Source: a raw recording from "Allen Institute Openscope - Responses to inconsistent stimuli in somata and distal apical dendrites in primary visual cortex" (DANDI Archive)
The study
Head-fixed mice on a running disc were habituated over days to consistent visual sequences (Gabor images, squares flowing one way). Inconsistent events were then introduced during two-photon imaging of pyramidal neurons in primary visual cortex, in one of four planes: cell bodies or distal apical dendrites of layer 2/3 or layer 5.

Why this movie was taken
One of many sessions (session 2 of 3 for this animal), not chosen for what it shows. Awake female mouse 418779 (Rbp4-Cre_KL100;Camk2a-tTA;Ai93, 85 days old); layer 5 cell bodies, 375 µm deep. One greyscale panel: GCaMP6f, brighter when calcium rises with activity. Clip 0 to 47.58 s, 160 frames about 0.3 s apart, each averaging 9 raw frames, so brief events are blurred. Pixels 0.781 µm. Motion-corrected by the authors, edges cropped, lightly smoothed, fixed contrast; may be rotated or mirrored. Squares flow leftward at 50 degrees/s throughout; 25% reverse from 13.2 to 15.2 s. Running (2 s means): 0 until 14 s, 2 cm/s at 14-16 s, 50 at 16-20 s, 16 at 20-22 s, then 0. Pupil: 0.33-0.35 mm before 14 s, 0.50 at 14-16 s, 0.63 at 16-18 s, back to 0.34 by 44-46 s, 0.42 at the end.

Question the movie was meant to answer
Does fluorescence in layer 5 cell bodies change around the inconsistent flow, or with running and pupil size, and in which cells?

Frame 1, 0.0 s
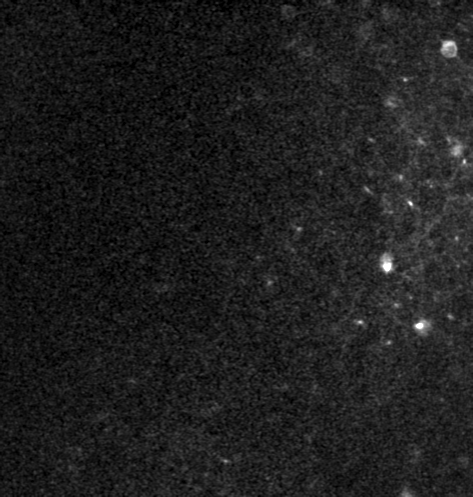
Layer 5 pyramidal neurons carry much of the output of primary visual cortex. They collect visual drive on basal dendrites near the soma, while the apical dendrite, reaching toward the surface, receives much of the feedback from other areas. When such a cell spikes, voltage-gated channels admit calcium, GCaMP6f binds it and brightens, then dims over some hundreds of milliseconds as calcium is cleared. Arousal and running also change these cells' gain through neuromodulators and long-range inputs. The experiment asks whether cells that have adapted to a learned leftward flow respond when a quarter of the squares reverse, or instead follow behavioural state.

Now the mouse is still, its pupil is small, and the flow is consistent, so this is a quiet baseline. Few somata stand out: one is a ring around a dark centre, as expected when GCaMP stays out of the nucleus, and two others each hold a very bright, compact spot beside a dimmer body. Small dots and short streaks among them are probably dendrites cut by the plane. Most of the field is near noise, through silence, sparse Rbp4-driven expression or poor light collection. The bright spots could be active calcium, high resting indicator or autofluorescent granules; only changes over time can separate these.

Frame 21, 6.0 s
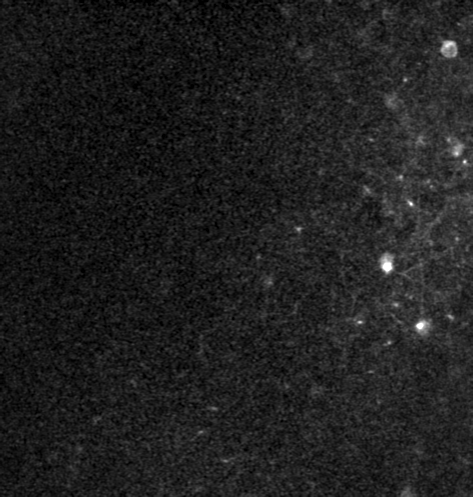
Layer 5 stays mostly quiet while the mouse sits still and the flow remains consistent, but single neurons are sporadically active. The dim soma just above the upper bright cell brightens slightly around 3.9 s and is back near background by 5.1 s, which fits a few spikes followed by calcium clearance. At 4.5 to 4.8 s a small spot beside the lower bright cell brightens strongly, with faint branches next to it, and fades by 5.1 s. A compact spot touching the soma near the field's edge then flares at 5.1 s with thin processes leading from it and is nearly gone by 6.0 s, while that soma changes little. Both spots are probably dendrites crossing the plane. These events come one at a time and have no shared trigger visible here, so this looks like independent baseline firing.

The ring-shaped soma holds steady, which favours resting indicator over ongoing bursts. The two compact bright spots are saturated at this contrast, so their steadiness says little: calcium changes in them could not be seen.

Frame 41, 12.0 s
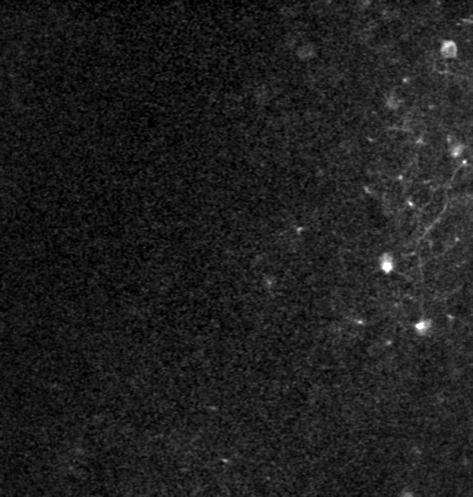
Individual layer 5 neurons are still firing on their own, and now their dendrites show it. At 10.8 s the uppermost spot flares together with a straight neurite running to the field's edge and a long dendrite descending past a dim soma. This set has faded by 11.1 s, when the spot beside the lower bright cell flares with a fan of thin branches and with processes beside the upper bright cell. Each spot is probably an apical trunk cut crosswise, with oblique dendrites lying in the plane and its soma deeper. Spikes spreading back into these dendrites are the likely source: in visual cortex, layer 5 trunk signals follow somatic ones closely and branch-specific events are rare in the apical tuft (PMC6974354).

Other dendrites follow near the ring-shaped soma at 11.7 s, and by 12.0 s a long, winding neurite stands out near the edge soma. Neighbouring spots stay sharp and steady, so calcium explains these neurites better than a focal shift. Earlier, the soma above the upper bright cell brightened at 6.9 s and a separate spot at 8.1 s. This is the spontaneous background, or responses to the ongoing flow, against which later changes must be judged.

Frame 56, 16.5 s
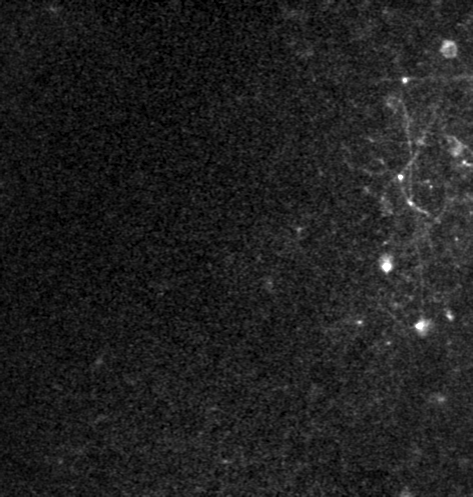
Layer 5 becomes much busier, first around the reversal and then as the mouse breaks into a run. A rounded soma away from the main group brightens at 12.6 s and peaks at 12.9 s, before the reversal begins at 13.2 s, so this burst is not a response to it. At 13.5 s neurites and a dot near the lower bright cell flare with others at the far edge; at 13.8 s a trunk-like spot with dendrites on both sides follows, with several dots in the dark tissue. More structures brighten in these two frames than at any earlier moment, which could be a brief response to the reversal. It is one trial, however, and the edge soma and upper bright cell dim in the same half second, so the tissue, and perhaps the mouse, was moving. The soma above the upper bright cell brightens at 14.4-14.7 s.

A second cluster starts at 15.9 s, with dendrites around the edge soma and the rod-like spot beside the lower bright cell. At 16.5 s the uppermost spot and its neurites light up, as at 10.8 s, with another trunk whose branches radiate from it. Running brings noradrenergic and cholinergic drive in other cortical recordings, which could raise the cells' gain. The ring-shaped soma does not brighten, so the response is selective.

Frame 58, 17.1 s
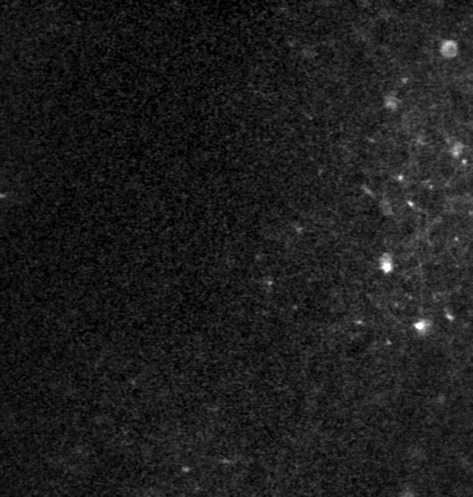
The strongest burst at run onset is already ending although the mouse is still in its fast-running period, but not every cell stops at once. The fan of thin dendrites and the straight neurite weaken by 16.8 s and are nearly gone at 17.1 s. The uppermost spot falls over the same steps, while the trunk between it and the upper bright cell is still bright at 16.8 s before dimming. Thin branches probably fade first because they have more membrane per volume to pump calcium out, and because their weaker signal sinks into the noise sooner. The rod-like spot beside the lower bright cell, bright since 15.9 s, declines more slowly, so its neuron probably kept firing longer.

The dim soma below the uppermost spot brightens and looks more compact by 17.1 s, which is probably calcium rising in another neuron during the run. The tissue has also moved a little: the ring-shaped soma's dark nucleus partly fills in, which its own firing would not readily explain because the indicator stays out of the nucleus. That may hasten the loss of the thinnest dendrites, but the trunks stay in place and fade like calcium.

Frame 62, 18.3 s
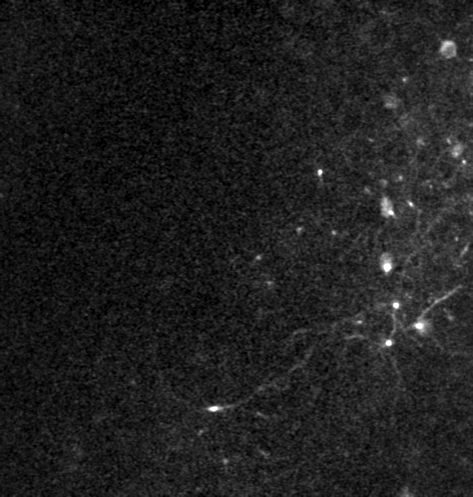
Layer 5 neurons fire in a second, broader burst while the mouse is still in its fast-running period. The dim soma below the uppermost spot peaks at 17.4 s and is near baseline by 17.7 s, a short somatic transient. At 18.0 s the spot touching the edge soma flares for one frame, and two trunk-like spots near the lower bright cell begin to brighten. By 18.3 s both are intense, with a dendrite linking them and thinner branches spreading outward. A thicker dendrite runs past the lower bright cell toward them and probably belongs to the same arbor. A winding neurite well over 100 µm long leads to a bright, tapered spot, probably a trunk cut obliquely, and a separate spot in the darker tissue flares too. The rise within about 0.6 s fits spikes spreading back into several neurons' dendrites, probably helped by arousal.

The soma above the upper bright cell more than doubles its brightness between 17.7 and 18.3 s while its neighbours hold their shape, so it is probably firing as well. The ring-shaped soma still changes slightly, so depth is not constant, but calcium is the better explanation for all the strong signals.

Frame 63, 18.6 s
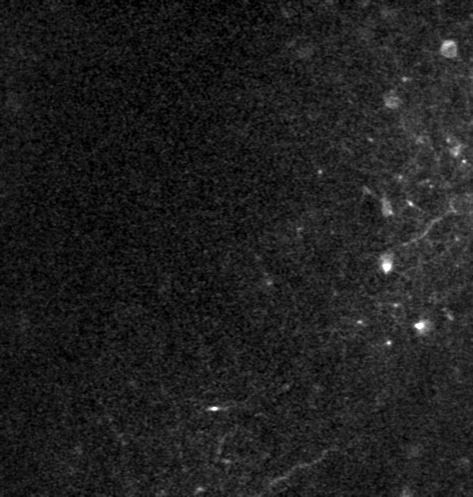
The neurons that fired around 18.3 s are already losing calcium, while other dendrites light up within a single 0.3 s step. The two trunk-like spots beside the lower bright cell and the separate spot in the darker tissue stay in place but dim sharply. An apical trunk running vertically should remain visible through a small depth shift, so falling calcium is the likelier cause, near the fast end for GCaMP6f. The linking dendrite and the winding neurite have largely gone, while the tapered spot at the neurite's end is still bright. The soma above the upper bright cell loses about half of its rise and keeps its outline, as expected from clearance after a burst.

A long, forked dendrite now leads toward the upper bright cell, though a visible join is uncertain, and two more dendrites appear far below near the edge of the field. These probably belong to neurons firing slightly later in the run, because the structures around them stay put. A small change of focus could add to what is seen of the thinnest branches.

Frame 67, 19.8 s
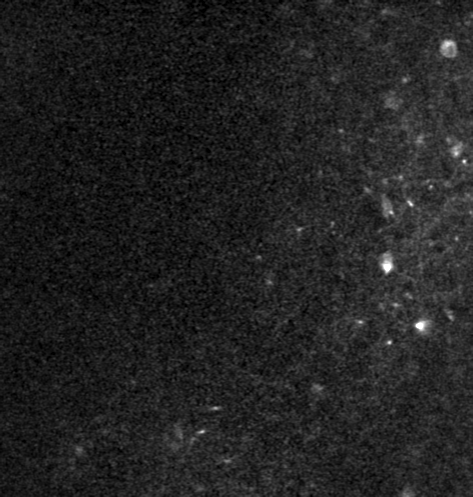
The dendritic activity of the past second subsides while the mouse is still in its fast-running period, so fast running alone does not hold these neurons at high calcium. The forked dendrite near the upper bright cell weakens by 18.9 s and is lost by 19.8 s. The two dendrites far below are brightest at 18.9 s, faint by 19.2 s and gone by 19.5 s, as expected if calcium is pumped out after a burst. The elongated, tapered spot collapses by 18.9 s and is back near baseline by 19.2 s.

Single structures still fire. A dot above the lower bright cell flares at 18.9 s and again at 19.5 s, and by 19.8 s a short neurite lights up beside a dim, soma-like patch in the lower tissue. The soma above the upper bright cell fades to 19.2 s, then recovers modestly by 19.8 s together with the trunk-like spot beneath the lower bright cell. Renewed spikes or a small change of depth could each explain that shared recovery. The two brightest cells stay steady, though their cores are saturated.

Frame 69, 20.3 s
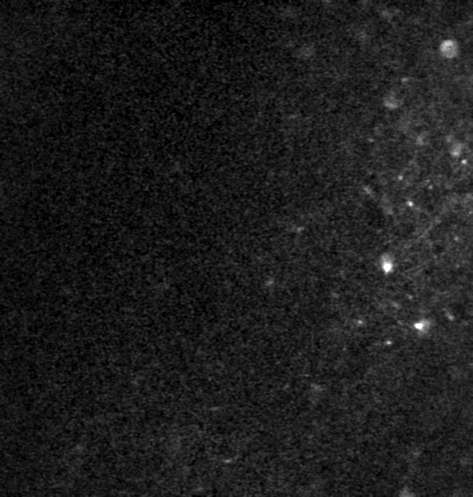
Firing dies away and the tissue shifts slightly through the imaging plane as the mouse comes off its fastest running. The edge soma, the upper bright cell's body and the lower bright cell all lose brightness together between 19.8 and 20.3 s, which independent neurons would not do by calcium alone. Brain movement as the gait changes is the likely cause.

The soma above the upper bright cell also dims, at 20.0 s and again by 20.3 s, until it is almost lost. Part of this is probably the same shift, but its decline after the 19.8 s rise is also what calcium clearance would give, so the two cannot be separated here. The short neurites in the lower tissue fade within the same half second, from either cause. No new trunk or fan of dendrites lights up. A thin, straight dendrite angling toward the upper bright cell stays only faintly in view, so it gives no clear sign of fresh spiking. Layer 5 is quiet at this moment even though arousal, judged by the pupil, is still high.

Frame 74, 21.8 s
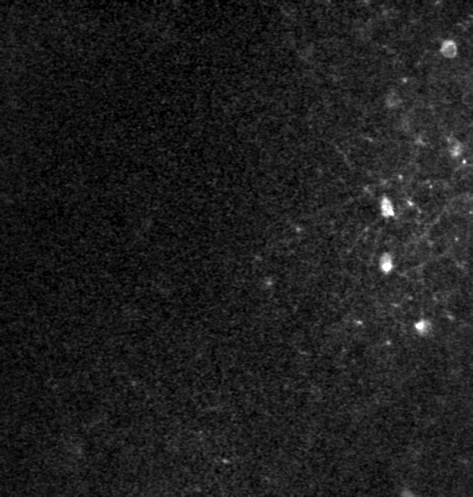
A layer 5 neuron fires strongly as the mouse slows from its run, the clearest somatic response so far. The soma above the upper bright cell, nearly lost at 20.3 s, is dimly visible again by 21.2 s and then flares between 21.5 and 21.8 s. The upper bright cell and edge soma had already regained their brightness by 21.2 s, so the tissue had settled before the flare, and a calcium rise from a burst of spikes explains it better than depth. A small dot just above the soma lights up in the same frame, and thin processes spread below and around it. These are probably its own dendrites invaded by the spikes, though not all can be traced to the soma.

The burst comes more than 6 s after the reversal ended, so a direct stimulus response is unlikely; lingering arousal or ongoing flow could drive it. Earlier, two small spots near the edge soma, probably dendrites in cross-section, brighten together at 20.6 s and fade by 20.9 s, a brief event.

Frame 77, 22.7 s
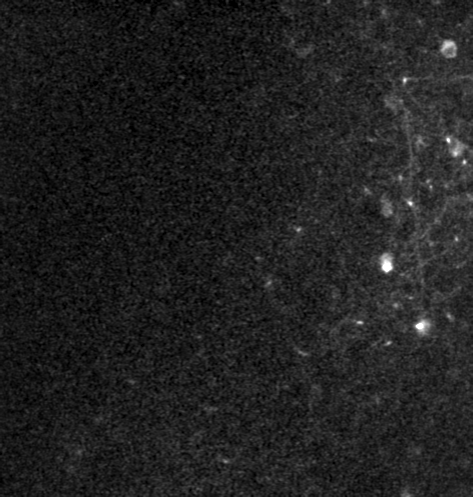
The soma that flared is now clearing its calcium, which supports a short burst of spikes rather than sustained firing. It dims at 22.1 s, again by 22.4 s and further by 22.7 s, keeping the same outline, with a decay time near half a second that suits GCaMP6f. The fine processes below it fade by 22.1 s, as expected if they were its own dendrites. A short neurite beyond the lower bright cell lights up at 22.1-22.4 s, probably from another neuron.

As running ends, other dendrites light up. By 22.7 s the uppermost spot brightens with the straight neurite leading from it and the long dendrite that descends past the dim soma, while a spot beside the edge soma flares separately. The uppermost spot, straight neurite and long dendrite also lit up together at 10.8 and 16.5 s, before and during the run. Their recurrence favours one neuron whose spikes spread through its dendrites over dendrites that merely moved into the plane.

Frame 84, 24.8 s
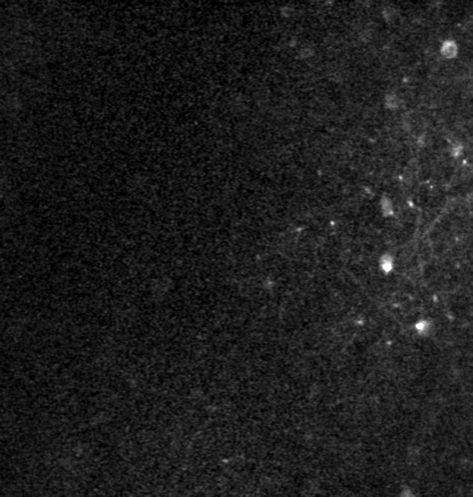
Layer 5 neurons keep firing in brief, repeated bursts after the mouse has stopped running, so running itself is not required. By 23.0 s a trunk-like spot beside the lower bright cell flares with a fan of thin branches below it and dendrites beside the upper bright cell, the same set that lit up at 11.1 s. The branches fade first, the spot is dim by 23.9 s, and both groups brighten again at 24.2 s. They may belong to one neuron or share input.

The soma above the upper bright cell fires again: it more than doubles its brightness at 23.6 s, with the small dot above it, then decays to near its earlier level by 24.5 s. A smaller rise follows at 24.8 s. Unlike at 21.8 s, the mouse is now still, but its pupil remains wide, so lingering arousal may contribute.

The uppermost spot fades by 23.6 s and returns at 24.2-24.5 s with its straight neurite and, more faintly, the long dendrite. By 24.8 s most of this has faded, and a single new dot appears in the darker tissue.

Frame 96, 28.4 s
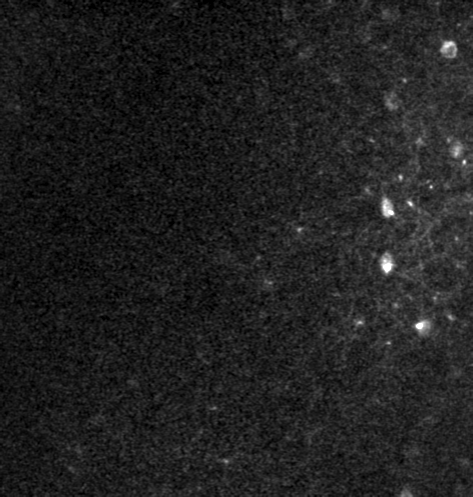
The soma above the upper bright cell becomes strongly active again although the mouse is still, so this neuron does not need running to fire. It is near background at 26.0 s and stays faint until 27.5 s. It then jumps at 27.8 s, dips at 28.1 s and jumps higher at 28.4 s, which fits two bursts of spikes 0.6 s apart, the second adding to calcium left by the first. Its outline stays the same throughout and the bright cells around it hold their brightness, so depth adds little. Ongoing flow or internal network activity could drive it; the reversal ended 13 s earlier, making a direct response unlikely. The pupil is still wide, so lingering arousal is possible.

Elsewhere activity stays sporadic. At 25.7 s the uppermost spot, its straight neurite and the long dendrite light up together once more, then fade by 26.0 s. A dot far below the lower bright cell brightens at 25.7-26.0 s, and a short neurite near the edge soma flares at 27.2 s and fades by 27.5 s, probably from brief, independent firing.

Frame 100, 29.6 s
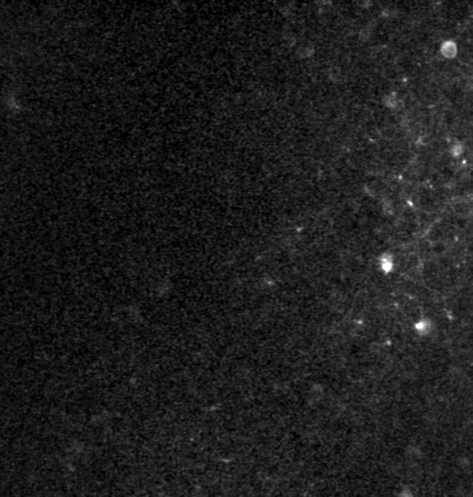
The neuron above the upper bright cell loses almost all its signal within about 1.2 s while the mouse stays still. Its soma dims sharply by 28.7 s, is faint by 29.0 s and is barely above background by 29.6 s. Each 0.3 s step removes close to half of the remaining signal, a graded decline that fits calcium being pumped out after a short burst and the decay of GCaMP6f. The compact spot on the soma's edge fades along with it, as expected if it is part of the same cell.

The surrounding cells give no reason to invoke a change of depth: the ring-shaped soma, the edge soma and both bright cells change little in brightness over the same second. What remains of the soma is a thin, dim silhouette, probably its resting indicator. A straight dendrite angling toward the upper bright cell is faintly visible but does not clearly strengthen. Other cells show no sustained new activity, apart from a small spot in the darker tissue at 29.0 s, and nothing here points to the reversal.

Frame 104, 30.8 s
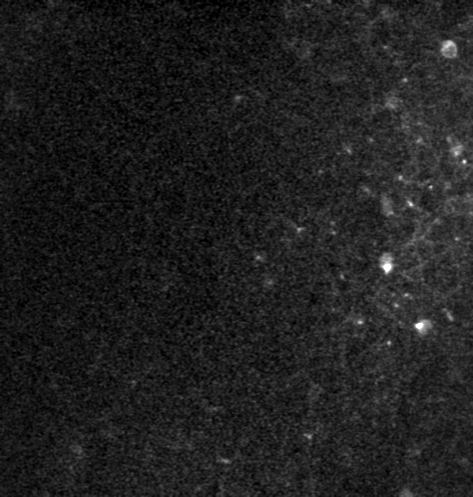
The neuron above the upper bright cell becomes weakly active again while the mouse stays still. Its soma is barely visible at 29.9 s, brightens within one 0.3 s step at 30.2 s together with the compact spot on its edge, and falls back by 30.5 s before rising slightly at 30.8 s. That fits a few spikes, far fewer than at 28.4 s. The edge soma also brightens a little at 30.2 s, so a slight shift of the tissue may add to the change, but the lower bright cell holds steady.

The dendrite angling toward the upper bright cell stays faintly in view and does not follow this soma, so it probably belongs to another neuron.

Several small, widely scattered spots appear by 30.8 s, including a close pair near the upper bright cell and others in the darker tissue. Because they lie far apart and rise together while most structures hold steady, they probably mark the start of calcium signals in several dendrites rather than a change of focus. No large response is visible yet.

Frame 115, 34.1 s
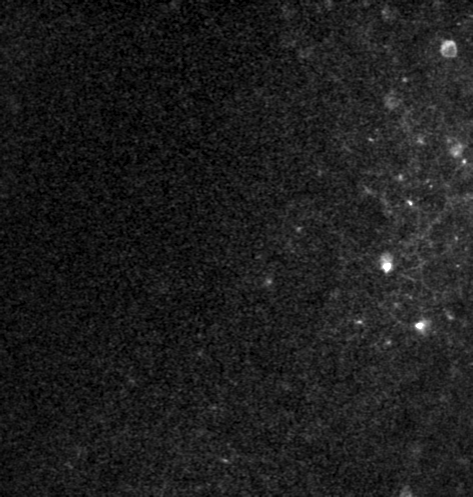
Several scattered layer 5 dendrites light up together while the mouse sits still, and then single neurons fire separately. At 31.1 s at least five well-separated structures flare in one frame: one of the close pair of spots near the upper bright cell, an elongated spot further up, and several dots and a short neurite in the dark lower tissue. Most are gone by 31.4 s, the pair's spot by 32.0 s. Three of them, two dots and the neurite, also lit up within 13.5-14.1 s during the reversal, so that combination does not need a reversal; shared network input, or branches of one neuron, could recruit them.

At 32.0 s the uppermost spot flares with its straight neurite and long dendrite, the set also seen at 10.8, 16.5 and 22.7 s. This strengthens the case for one neuron, and shows again that it can fire without running. The set is nearly lost by 32.3 s. At 32.6 s the trunk-like spot beside the lower bright cell flares with dendrites beside the upper bright cell, and a soma far out in the dark tissue brightens. The field is then mostly quiet.

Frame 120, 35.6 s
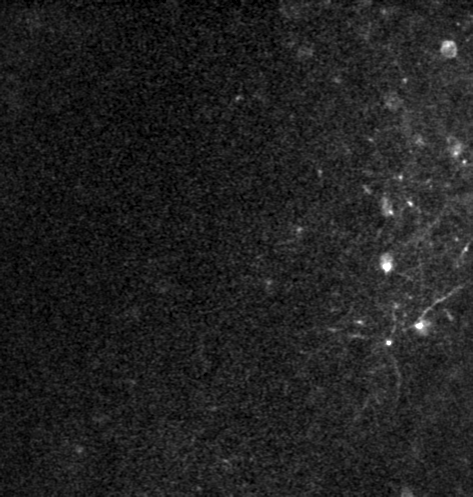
One layer 5 neuron probably fires a burst at the end of this interval while the mouse sits still. Its dendrites are quiet through 35.3 s. By 35.6 s a trunk-like spot below the lower bright cell flares, with thin branches reaching several ways from it, and a thicker dendrite runs from the field's edge past the lower bright cell toward the same spot. That dendrite probably belongs to the same arbor and only crosses the bright cell, whose body changes little. The spot, the thicker dendrite, the link beside it and a streak near the field's edge all lit up together at 18.3 s during the run, so the same neuron probably fires again, now at rest. Spikes spreading back from an out-of-plane soma would load the whole arbor within one 0.3 s step.

The soma above the upper bright cell fires weakly on its own: it rises at 34.4 s, fades by 35.0 s and rises again by 35.6 s. It had much the same brightness at 34.4 s, when the fan was absent, so the two are separate neurons or at least not always coupled.

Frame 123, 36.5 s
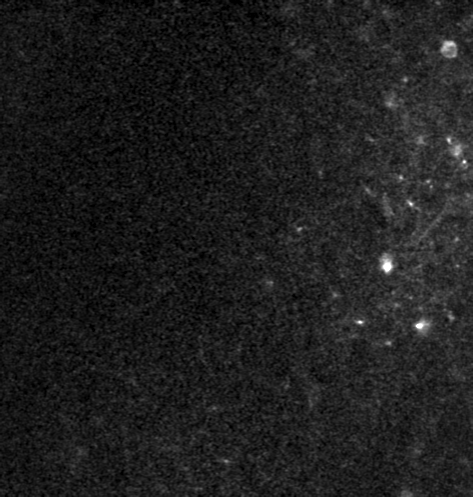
At least two layer 5 neurons probably fire in quick, overlapping succession while the mouse sits still. The trunk-like spot below the lower bright cell stays bright at 35.9 s and is dim by 36.2 s. A second spot nearby, the one whose fan appeared at 23.0 s, rises by 35.9 s, stays intense at 36.2 s as the first fades, and dims by 36.5 s. Dendrites beside the upper bright cell light up with this second spot, as they did at 11.1, 23.0 and 32.6 s, which favours one arbor or a reliably shared input. Network input could recruit the two trunks in sequence.

A third spot, farther out in the dark tissue, flares only at 35.9 s, consistent with a very brief event; it also flared at 18.3 s. Its neighbours keep their shape, favouring calcium. The soma above the upper bright cell peaks modestly at 35.9 s and decays by 36.5 s. The fans and the thicker dendrite are largely gone by 36.5 s, as expected from clearance.

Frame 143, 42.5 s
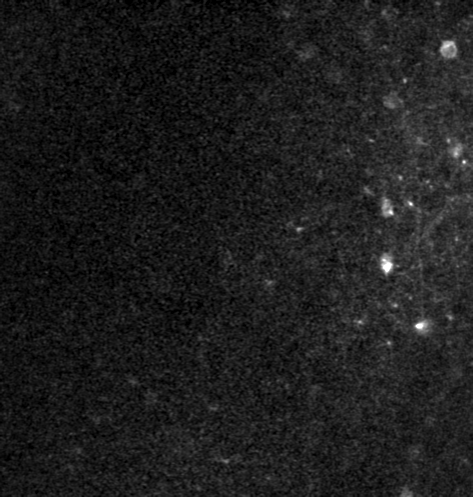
Layer 5 keeps producing brief, separate events while the mouse sits still and its pupil constricts, though none as broad as those during the run. At 37.7-38.0 s the trunk-like spot between the edge soma and the upper bright cell flares with branches radiating from it, as it did at 16.5 s early in the run. At 38.3 s two dendrites in the lower tissue light up for a frame or two, the same pair seen at 18.6-18.9 s, so calcium rather than depth explains both appearances. At 38.9-39.5 s a forked dendrite with two long branches brightens at the field's edge, and at 41.3 s the isolated spot in the dark tissue flares for one frame. Each set is dark again within about a second.

The soma above the upper bright cell brightens at 37.4, 39.5 and 42.5 s, each time within a step or two and with the same outline, and decays between. These are probably small bursts of spikes, weaker than those of 21.8-28.4 s, which fits arousal waning, although one cell's decline cannot show the cause. No common trigger is visible.

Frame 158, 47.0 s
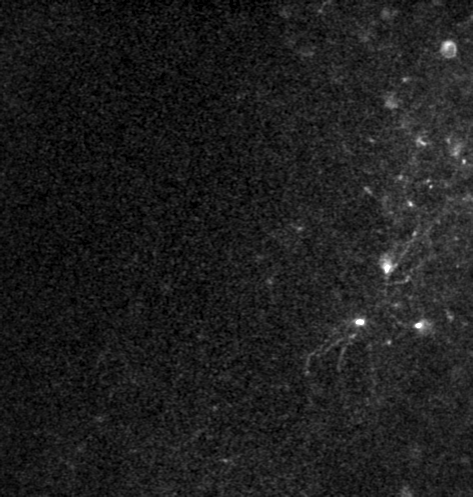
Several layer 5 neurons fire in separate events while the mouse stays still. At 43.4 s the dim soma below the uppermost spot flares to nearly twice its displayed brightness, with a thin process beside it, and is close to baseline by 44.0 s. This is its strongest transient in the clip so far, larger than the one at 17.4 s during the run, so running is not needed. At 45.2 s the soma above the upper bright cell rises with the small dot above it. At 45.5 s the spot between the edge soma and the upper bright cell flares with branches running out in several directions, as at 16.5 and 37.7-38.0 s, then is back near baseline by 46.1 s.

From 46.7 s the trunk-like spot beside the lower bright cell brightens, and by 47.0 s it is intense, with long branches beyond it and two dendrites beside the upper bright cell. This pairing, also seen at 11.1, 23.0 and 36.2 s, favours a shared arbor or input over coincidence. The edge soma and both bright cells dim together at 46.7 s, so the tissue moves slightly, but movement would not repeat this pattern. The pupil widens near the end, perhaps through rising arousal, but one event cannot show that.

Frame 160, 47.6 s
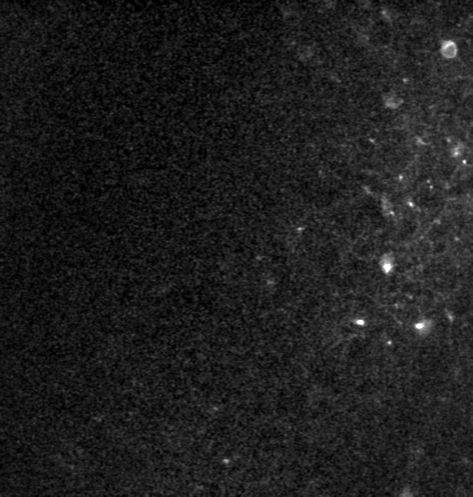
The neuron behind the trunk-like spot reaches its fullest dendritic signal at 47.3 s and then starts to clear its calcium: its thin branches are bright for only about half a second. At that peak its branches converge just beneath the spot, which strengthens the case for one arbor filled by backpropagating spikes. The dendrites beside the upper bright cell strengthen in the same step, again suggesting shared input or a common neuron. Two pass close to that cell's base, but its body is dimmer than usual while they are bright, so they need not be its own.

By 47.6 s the thin branches are almost gone while the trunk stays bright. Fine dendrites probably clear faster, although the trunk was near saturation at its peak, which hides the start of its decline. The soma above the bright cell rises slightly again in the same step.

Over the clip, layer 5 activity is mostly brief and cell-specific, with the same arbors firing repeatedly. It is densest during the run but recurs at rest. A short cluster follows the onset of this single reversal, and one trial cannot show whether the reversal caused it.

